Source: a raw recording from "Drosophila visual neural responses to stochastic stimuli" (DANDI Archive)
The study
The authors image neurons of the motion-detection circuit in the optic lobe of living fruit flies during visual stimulation. They alter ion channel expression in single cell types and ask how the timing of excitatory and inhibitory inputs relates to the speed tuning of motion detection.

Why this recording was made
It is one of many in the collection, from a female control fly with no manipulation listed; other flies express NaChBac or extra slowpoke in Mi1. Axons of Mi1 neurons, excitatory medulla inputs to T4 cells, carry GCaMP6f (brighter when calcium rises). One two-photon fluorescence panel, 930 nm excitation. The clip is an excerpt of 780 of 11369 raw frames, 4 averaged per frame, about 0.31 s apart, 0 to 59.69 s; times assume 13 Hz (the series header says 3 Hz, taken to be an error). Scale, and what was shown to the fly during the clip, are not stored. Stored frames appear already motion-corrected, so black margins and jumps can occur; 23 raw frames were moved back. Light smoothing, fixed contrast, 2x enlargement; bleaching not corrected. Stripes or uniform flicker are probably stray stimulus light. Orientation may be rotated or mirrored.

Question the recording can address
Does the calcium signal in Mi1 axons change during the clip and, if so, where and when, as distinct from tissue movement or stray light?

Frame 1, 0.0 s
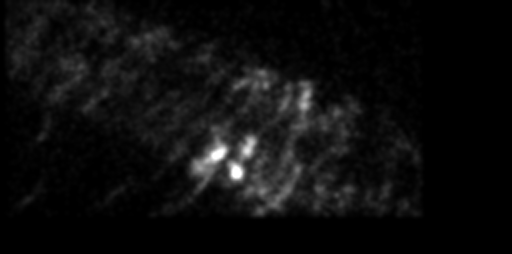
Mi1 neurons repeat once per column across the fly's medulla, each carrying local luminance signals from its outer layers to its inner ones. In other work, photoreceptors drive L1, whose glutamate inhibits Mi1; a brightness increase relieves that inhibition, so Mi1 depolarizes, calcium enters its terminals and it releases acetylcholine onto T4 dendrites in layer M10. T4 combines this excitation with differently timed inputs, including inhibition, to compute direction. The study changes Mi1's channels to shift that timing: NaChBac adds a voltage-gated sodium conductance, slowpoke a calcium-activated potassium conductance. This control fly shows Mi1 with its native channels, and GCaMP6f will report any calcium change.

Now the Mi1 population is unevenly labelled: three compact swellings, probably axonal varicosities or terminal pieces, far outshine their neighbours, while thin neurites and diffuse arbors nearby and across the rest of the tissue stay dim but detectable. The roughly parallel processes fit columnar axons cut obliquely. The bright swellings may hold more calcium, but more indicator or more axon in the focal plane would look the same, and one frame cannot separate these. The dim arbors set the baseline; a true response should change brightness within an arbor that stays in place.

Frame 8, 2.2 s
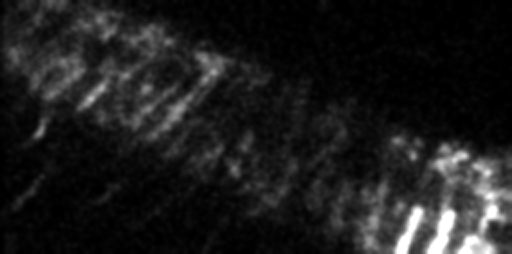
Mi1 axons in one group of columns take up calcium while those in the middle of the field lose it, so the population is being driven locally. At the lower end of the band, the arbors are dim at 1.2 and 1.5 s, begin to brighten at 1.8 s and flare at 2.2 s, both in the clustered terminals and in the thick parallel axon segments beside them. Several columns at the opposite end brighten more modestly. The middle columns keep their own timing: the three swellings fade step by step, losing about two thirds of their signal by 2.2 s, while an outer-edge arbor peaks at 0.6 s and a deep cluster nearer the lower end almost doubles by about 0.9 s and then fades. These opposite changes in place mean that much of the early brightness was calcium, not only extra indicator or axon.

Because Mi1 columns map visual space, the likely cause is brightening in some parts of the fly's view, relieving L1 inhibition there, but the stimulus is unknown. Part of the lower end lies in the black margin before 0.9 s, so its earlier state is unknown; afterwards the arbors stay put, and the dark surround argues against stray light.

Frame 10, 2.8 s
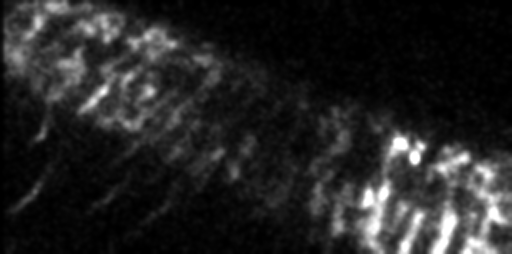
The active zone in the Mi1 array is shifting from column to column. At the lower end, the next column toward the middle takes up calcium: its two compact swellings, dim at 2.2 s, brighten at 2.5 s and more at 2.8 s, along with the axon and varicosities below them. The column beyond it begins to brighten weakly, while one of the first thick axon segments is already fading and the neighbouring terminals ease after 2.5 s. At the opposite end, the long process nearest the middle dims as arbors farther out brighten, so both active patches advance in the same direction.

Each Mi1 probably follows light in its own column, so a bright feature sweeping across the fly's view would produce this sequence without calcium spreading between cells; separate local brightenings could too. The swellings hold their positions while neighbours change oppositely, which neither stray light nor a uniform tissue shift explains.

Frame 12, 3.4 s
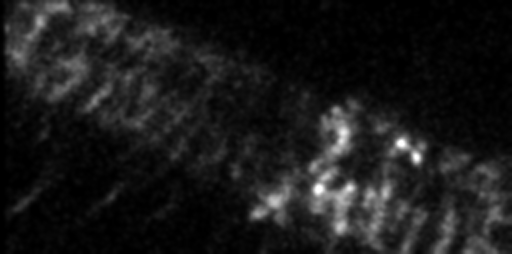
Calcium activity has moved on by another column or two toward the middle of the Mi1 array, while the columns behind it recover. The column that was only faintly active at 2.8 s changes little at 3.1 s, then flares by 3.4 s in both its curved upper arbor and the varicosities below, and a separate cluster still nearer the middle follows the same course. Near-simultaneous brightening along a column fits depolarization spreading through each neuron.

Behind this front, the thick axon segments have already dimmed by 3.1 s. The two compact swellings, activated later, visibly fade only by 3.4 s, although clipping may hide an earlier decline. Calcium entry has probably fallen as pumps and exchangers clear the ion; either light leaving these columns or Mi1's own transient response could end the drive.

The opposite end also dims, leaving its outermost arbors brightest. Neighbours fading and brightening in place strengthen the case for a sweeping stimulus, though successive local brightenings remain possible.

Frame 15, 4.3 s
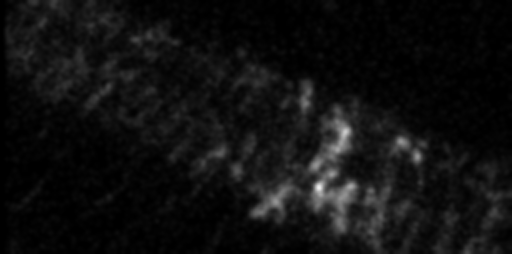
The most active Mi1 neurons pass their calcium peak, and weaker activity appears in columns nearer the middle. The curved arbor, the varicosities beneath it and the neighbouring cluster all brighten further at 3.7 s. The cluster falls clearly by 4.0 s, while the curved arbor and varicosities drop mostly by 4.3 s. At 3.7 s a thin neurite seems to link the curved arbor to the cluster, so the cluster I called separate may be another layer of the same cell, its calcium clearing sooner.

By 4.3 s a short process at one edge of the band and small terminals near the other edge have brightened, probably different levels of the next columns along their oblique axons. This extends the advance, as a sweeping stimulus would predict, but one frame of modest brightening is early evidence.

The opposite end dims broadly without a clear new front, so two matching sweeps are less certain. Pumps and exchangers are probably outpacing calcium entry there.

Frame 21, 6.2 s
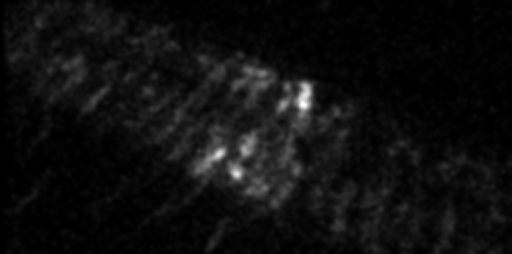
Calcium activity has now moved into the middle of the Mi1 array, confirming the advance only hinted at by 4.3 s. The curved arbor and its varicosities fall steeply by 4.6 s and are near baseline by 4.9 s, so calcium clears within a few hundred milliseconds once entry drops. The short process at one edge pauses at 4.6 s, then it and the terminals at the other edge rise from 4.9 s to a maximum near 5.5 s and remain bright at 6.2 s. Thin parallel axons in the columns ahead brighten modestly around 5.2 s.

This slower rise and plateau across several columns suggests prolonged drive, perhaps because a bright feature slowed, widened or stopped; staggered responses could look similar. By 6.2 s a faint neurite descends from the short process toward the earlier cluster, which brightens slightly again while the curved arbor stays dim. That weakens my suggestion that cluster and curved arbor belong to one cell.

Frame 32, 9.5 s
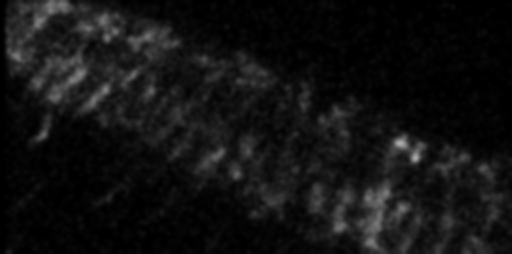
Mi1 activity leaves the middle columns, continues into the opposite end of the array and then reappears toward the lower end. The short process stays bright at 6.8 s, then weakens by 7.4 s and is dim by 8.0 s, while its neighbours decline unevenly until 9.5 s, so drive probably ends at different times across these columns. Opposite-end arbors nearest the middle brighten at 7.4 s, those farther out join by 8.0 s, and the outermost are active at 9.5 s, continuing the earlier direction of advance.

At the lower end, swellings and axon segments begin brightening at 8.9 s and are clearly active by 9.5 s. These are probably the columns activated near 2.8 s, so a repeating pattern, such as a slowly drifting grating, could be returning; one recurrence cannot establish a period. At 6.5, 7.1 and 7.4 s much of the lower end falls in the lost margin of realigned frames, so darkness there is not silence.

The middle varicosities dim and recover while a deep neurite does the reverse, at 6.8 s and again at 8.3 s in frames with no lost margin, suggesting small focal shifts. My reading of the linking neurites at 3.7 and 6.2 s, and of which branches share a cell, is therefore insecure.

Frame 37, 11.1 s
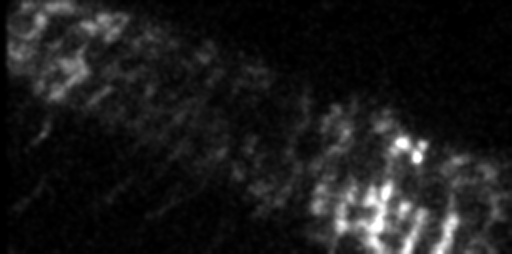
The lower-end Mi1 columns build toward a second strong calcium response, this time recruited more broadly than in the first pass. The two compact swellings lead, brightening steadily from 9.8 s and shining intensely by 10.5 s, where clipping may hide further change. The thick parallel axons beside them climb later and evenly from 10.2 s, while the deep axon segments and varicosities nearer the middle make a sharp rise at 11.1 s, along with weaker arbors. In the first pass the thick axons led the swellings, so the same columns have returned to activity in a different order. That weakens my idea of an identical repeating sweep; a wider or differently moving bright pattern, or irregular luminance changes, could explain it.

At the opposite end, a long process peaks at 10.2 s and fades as the ring-like arbor farther out brightens by 10.5 s, continuing the outward advance there. The middle columns sink toward baseline, probably as their drive ends. Because the ends rise while the middle falls and the surround stays dark, uniform stray light cannot explain the pattern.

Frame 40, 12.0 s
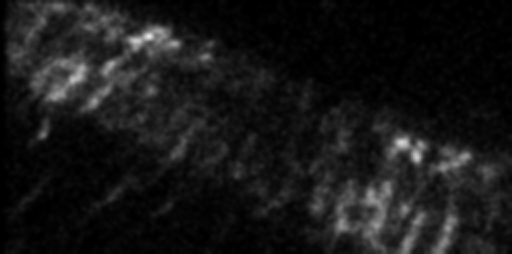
The lower-end Mi1 columns peak and then rapidly lose calcium, while drive at the opposite end moves back toward the middle. At 11.4 s the two swellings, the linked axon segments beneath them and weaker inner arbors flare together; the outer thick axons are already dimming, so neighbouring columns peak at different times. The flare eases by 11.7 s and collapses by 12.0 s, suggesting calcium entry fell sharply and clearance took over. One thin process below the middle of the band brightens in the same frame while its neighbours hardly change, so it probably carries its own column's calcium and is poor evidence of a focal shift.

At the opposite end, the outermost arbors fade as the long process and an arbor nearer the middle brighten from 11.4 s, the arbor reaching its brightest at 12.0 s. This inward shift contradicts a steady one-way sweep, so I now favour irregular luminance changes or a pattern that changes direction, still without stimulus data. A short terminal just beyond the swellings also brightens at 12.0 s, too recent to call a new front.

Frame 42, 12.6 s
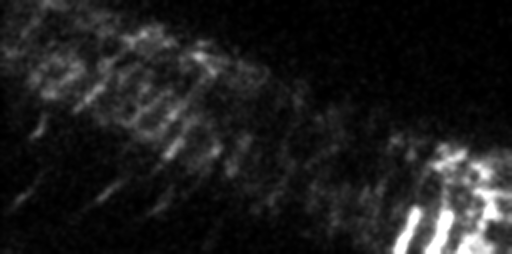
Calcium activity in the lower-end Mi1 columns now moves away from the middle, reversing the first pass. The two swellings and the inner arbor cluster lose calcium through 12.3 s, and the swellings are near baseline by 12.6 s. The terminal just beyond them stays active and strengthens, confirming the front I held back on at 12.0 s; terminals farther out join at 12.3 s, then these and the thick parallel axons flare to clipping at 12.6 s. Calcium entry there has probably far outpaced clearance.

At the opposite end, the ring-like arbor and the bright arbor beyond it fade by 12.6 s as a terminal nearer the middle and several thin processes brighten. Both active zones therefore advance in the same direction, opposite to that at 2.8 s, which favours a drifting pattern that reversed over irregular luminance changes. Thin processes below the band light one after the other, one at 12.3 s and its neighbour toward the lower end at 12.6 s, so they too probably report calcium along their own axons rather than a change of focus.

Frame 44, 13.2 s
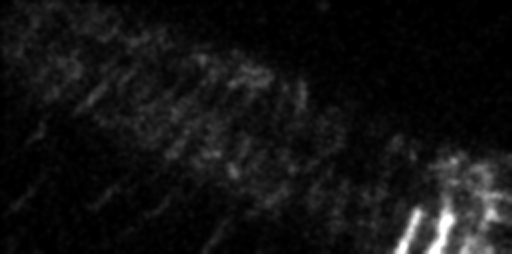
Reversed activity now enters the middle of the Mi1 array, while the lower-end columns begin to recover. At the opposite end, the arbors and the terminal nearest the middle fade. Farther inward, an arbor on the band's outer edge and the short process beyond it brighten by 12.9 s and stay visible at 13.2 s. Below the band, thin parallel axons brighten and fade one after another in the same direction, ending with the deep neurite under the middle columns at 13.2 s. The changes are small, but a focal shift would hardly run through them in order. Together they support the reversed drift, though the stimulus remains unknown.

In the lower-end columns, terminals ease at 12.9 s and drop steeply by 13.2 s, so calcium entry there has probably slowed. The two thick axon segments stay intensely bright, with one looking thinner at 13.2 s as its edges fall below clipping. Their lag may mean slower clearance, since thick axons have less membrane per volume, or simply a higher starting signal that clipping hides.

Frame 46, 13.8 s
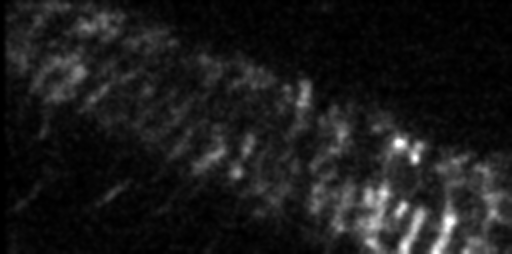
Reversed activity reaches the middle Mi1 columns, and then columns at both ends are switched on at once. By 13.5 s the short process and the varicosities deeper in the middle columns brighten together, so calcium rises at several levels of neighbouring axons, extending the sweep. At 13.8 s the two compact swellings, nearly dark one frame earlier, flare about fivefold with the deep axon segments, the curved arbor brightens, the fading thick axons turn upward again and opposite-end arbors more than double, all within one 0.3 s frame. The middle columns do not join and begin to ease.

In the same frame the dark surround outside the tissue roughly doubles in brightness. That is probably stray stimulus light, and its step is far too small to make the flares, so the likely event is a new, brighter stimulus that relieves L1 inhibition over many columns together. The swellings' flare therefore cannot be read as the sweep arriving, although their columns were next in line. A small registration shift ends here too, but it cannot light both ends and the surround while leaving the middle out. The thick axons' quick loss by 13.5 s also weakens my suggestion of slow clearance.

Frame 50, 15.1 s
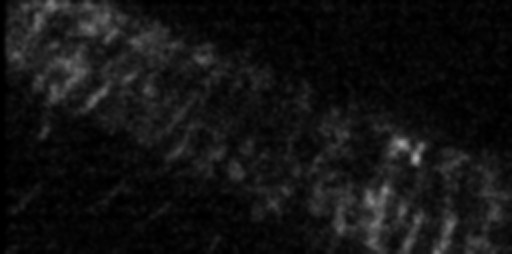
Mi1 columns at both ends of the array reach a calcium peak and then lose it together, as a shared onset response would. The swellings, deep segments and outermost opposite-end arbors peak at 14.2 s, the thick axons with them more modestly; a small arbor nearer the middle peaks at 14.5 s. By 15.1 s the swellings keep about half of their peak and the opposite-end arbors about half. A fine neurite arches from the larger swelling to a deep axon segment that rises and falls with it, so these are probably two levels of one Mi1. The middle short process and varicosities fade throughout.

The surround keeps its raised brightness while calcium falls, so darkening of the stimulus is an unlikely cause. In other work Mi1 answers the onset of a light flash with a transient that settles to a lower plateau [PMC13211874], and the decay here probably reflects the same adaptation, partly shaped in that work by feedback inhibition from C2 neurons. The near-simultaneous peaks at the two ends weaken the idea of a second feature still drifting through. Fading in place and sharp thin processes give little reason to invoke focus.

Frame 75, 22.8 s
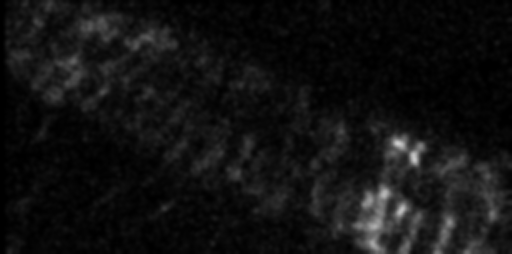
The Mi1 array quiets under light that appears steady, then answers with a series of brief flares, mainly in the lower-end columns. Signal at both ends keeps falling, and the swellings are weakest at 17.5 s while the surround holds its raised level, so Mi1 has probably adapted to a steady view. From 18.8 s the swellings flare repeatedly, at 18.8, 19.7, 21.2 and 22.5 s, losing a third to a half of their signal between peaks. The deep segments flare with them, and the thick axons and opposite-end arbors rise more weakly, clearly by 21.2 and 22.5 s. This recovery rules out bleaching as the main cause of the dimming.

The surround also begins to fluctuate from 19.1 s: it is brighter at 19.7 and 22.5 s, when the swellings flare, and darker at 20.3 s, when they are weak. If this is stray stimulus light, Mi1 is following light increments, as expected for an ON cell. The middle columns stay dim throughout, and the flares of the two ends share their timing, so no travelling front is seen. The shared timing again suggests that swellings and deep segments belong to the same Mi1.

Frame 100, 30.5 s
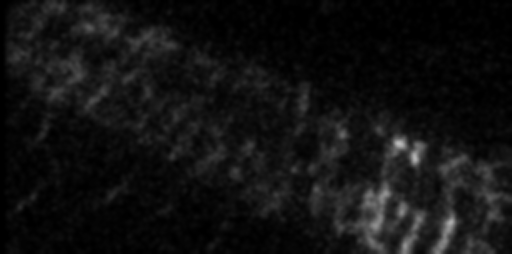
The Mi1 array falls back, fluctuates weakly and then flares sharply at both ends. The swellings and deep segments are dim by 24.0 s. Short rises at 24.9 and near 26.2 s die away within a second, and then at 28.9 s the swellings jump to near clipping with the deep segments, thick axons and opposite-end outer-edge arbors. By 29.5 s the swellings have lost almost two thirds of that signal, and by 30.5 s they have recovered part of it. The slow climb I might have inferred from widely spaced views is really a set of brief responses.

The surround is steady from about 24 to 28.6 s, then brightens at 28.9 s and dims strongly at 29.5 s, in step with the flare and the dip. A light increment followed by a decrement would explain both through L1. During that dip the short process in the middle, silent for about 15 s, brightens nearly threefold at 29.5 and 29.8 s and fades by 31 s, while the varicosities near it stay flat. So brief and local a change, opposite to its neighbours, is probably calcium in one column; its cause is unknown. The rest of the middle remains dim.

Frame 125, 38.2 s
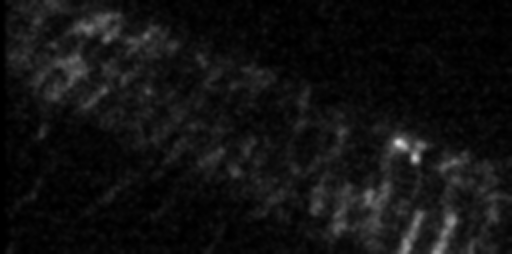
The Mi1 array fluctuates, drops into a deep trough and then recovers, with neighbouring lower-end columns at different strengths. The swellings dip at 31.1 s, recover to 32.9 s, then almost vanish from 34.2 to 34.8 s along with the deep segments and thick axons, while the opposite end fades less. The surround's fluctuations end at about 33.5 s, just before this trough, so the loss of light increments probably let Mi1 relax. The thin processes below the band fade too, but they carry calcium themselves, and the dim middle arbors keep their arrangement, so a focus shift is possible rather than shown.

Recovery starts in the lower end while the surround is steady. The swellings regain strength by 35.4 s and the thick axons flare at 36.0 s; at 37.2 s the swellings, thick axons and opposite-end outer-edge arbors brighten together, dip by 37.8 s and partly return by 38.2 s. The deep segments rise little, so they no longer track the swellings closely. A fine neurite now descends from the smaller swelling toward a thick axon, so my assignment of both swellings to the deep segments' cell is doubtful. The middle shows no travelling front.

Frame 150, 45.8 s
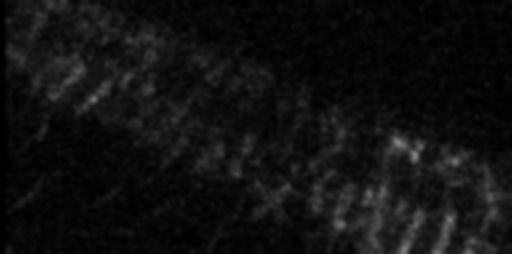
The Mi1 array shifts to strong flares shared by its two ends, separated by deep troughs. After fading by 39.4 s, the swellings, thick axons and opposite-end arbors flare together at 39.7 s, joined by the curved arbor, which reaches its brightest since about 14 s. They decline unevenly to a low at 41.8 to 42.2 s, then the lower end rises again from 42.5 s and peaks at 43.4 to 43.7 s with the deep segments and outer terminals, while the opposite end rises less. All collapse by 44.6 s and only begin to recover at 45.8 s, when the long opposite-end process brightens.

The surround fluctuates again between about 39.4 and 43.7 s, brightening at both major flares, and steadies as the array goes quiet. This fits brightening and darkening across much of the fly's view, relieving and restoring L1 inhibition. The middle hardly changes, so its columns seem not to share this drive.

Fine neurites join the outer terminals to the outer thick axon, suggesting one Mi1. Another links the larger swelling to the deep segments, which flare with it again. The two swellings rise and fall almost in lockstep, so whether they belong to one cell or two stays open.

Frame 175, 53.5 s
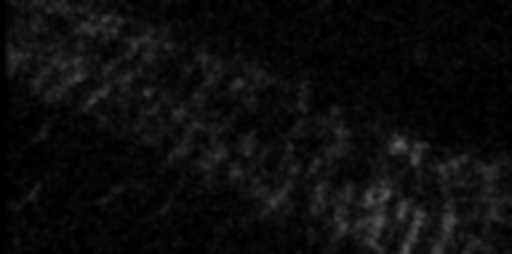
Mi1 columns at both ends of the array go through another calcium trough and then a strong shared peak. At the lower end, signal drifts down and is lowest at 48.3 to 48.6 s. The swellings, deep segments and thick axons then rise abruptly together at 48.9 and 49.2 s and hold an intermediate level through 51.7 s, so these neighbouring columns are now driven in common.

At 52.0 to 52.3 s the swellings flare to near clipping with the deep segments, thick axons and opposite-end outer-edge arbors. A second, smaller flare follows at 52.9 s, and all have fallen by 53.5 s as entry drops and clearance takes over. The middle varicosities stay near baseline through both trough and peak, so they are undriven rather than in opposite phase.

The surround is steady until 48.6 s, fluctuates from 48.9 s and is brightest at 51.7 to 52.0 s, as the strongest flare begins. That favours light increments over a broad part of the view that leaves the middle columns out, although no stimulus record confirms it. Thin processes below the band follow the same rises and falls, as expected if they carry calcium too, so they say little about focus. No travelling front is seen.

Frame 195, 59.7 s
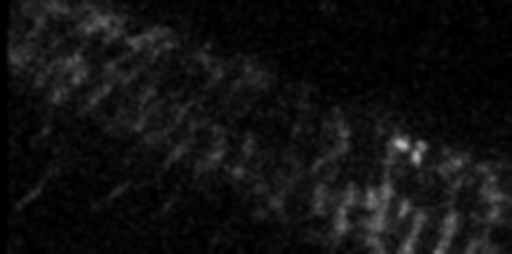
Lower-end Mi1 columns pass through another trough, rise in sequence, collapse and begin to recover. The swellings nearly vanish from 54.5 to 55.1 s. The outermost terminals lead, flaring at 55.1 s while the swellings are still dark; the swellings recover only partly at 55.4 s. At the opposite end the ring-like arbor brightens alone at 56.0 s. The thick axons then peak at 57.2 s, and one frame later the swellings approach clipping with a smaller rise in the deep segments. This order suggests drive moving inward again at the lower end, but the thick axons dip and rebound on the way, so no clean sweep is shown.

All fall by 58.8 s, probably as entry drops and clearance dominates. By 59.7 s the swellings and deep segments regain more than the outer terminals, with a neurite between them again supporting one shared cell; opposite-end arbors follow more weakly. The middle stays near baseline.

The surround is nearly constant from 53.5 s until the last second, so these local, staggered responses need no overall change in light; a spatial pattern of unchanging mean brightness could drive them. Over the clip, Mi1 calcium clearly changes column by column early, and largely together at the two ends after 13.8 s. What was shown cannot be settled without stimulus data.

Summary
Each Mi1 carries one column's luminance signal to T4. In other work, brightening relieves L1's inhibition, calcium enters Mi1 terminals and they release acetylcholine. Here GCaMP6f shows two regimes. Until 13.5 s columns are driven locally and in order. Middle swellings, bright at 0.0 s, faded gradually as lower-end columns flared at 2.2 s. Activity then passed column by column toward the middle (2.5-4.3 s), lingered there around 5.5-6.2 s and reached the opposite end by 7.4-9.5 s. Lower-end columns flared again near 11.1-11.4 s. From about 12 s recruitment ran the other way: thick axons farther out flared at 12.6 s, and a front entered the middle by 13.5 s. At 13.8 s both ends brightened at once, in the same frame that the dark surround roughly doubled, probably with stray light from a new stimulus. That response peaked at 14.2 s and decayed while the surround stayed brighter, an onset transient like that known for Mi1 [PMC13211874]. Afterwards the ends flared largely together (for example 22.5, 28.9, 39.7, 43.7 and 52.0 s), with the middle nearly silent. Columns fell within a few hundred milliseconds, probably as entry dropped and pumps and exchangers cleared calcium, though indicator kinetics contribute.

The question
Yes: Mi1 calcium changes, and the movie shows where and when. Between 2.2 and 4.3 s, neighbouring arbors brighten and fade in place, in sequence. At 12.6 s the thick axons are intense while middle columns are dim; at 0.0 and 6.2 s the middle is brighter. Uniform stray light or whole-tissue movement cannot produce such opposite changes. Stray light is present after 13.8 s, but its step and flicker are only a few percent of the flares, and the middle columns do not show it as activity; it is more useful as a rough clue to the stimulus. Focus may contribute to shared dips such as 34.5 s, but thin processes that fade then also carry calcium, so focus is not shown. At 6.5, 7.1 and 7.4 s parts of the lower end were not recorded. No stimulus record establishes the cause.

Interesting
1. Recruitment order reverses between the early passes and 12-13.5 s. A bright pattern changing direction could cause this, without signals passing between Mi1 cells; irregular local flicker is an alternative. Moderate confidence in the reversal, low in its cause. Test: align the recording with the stimulus log and map each column's receptive field.

2. After 13.8 s surround brightness fluctuates in bouts of about 5 s that recur roughly every 10 s, and the two ends' calcium follows it in the same or next frame (correlation about 0.45), while most middle columns do not. Mi1 may be following light increments over much of the view; scattered signal from the axons could inflate the link. A slowpoke fly in the same collection also shows shared activity with a bright surround and local patches with a dark one. High confidence in the step, moderate in the stimulus reading. Test: compare with the logged screen luminance.

3. Middle columns respond strongly before 13.8 s and barely afterwards, except one process at 29.5-29.8 s, when the ends dip. Their part of the view may be unlit or unchanging in the later stimulus, or their gain may have fallen. High confidence in the difference, low in its cause. Test: give identical flashes at every column's receptive-field centre before and after the switch.

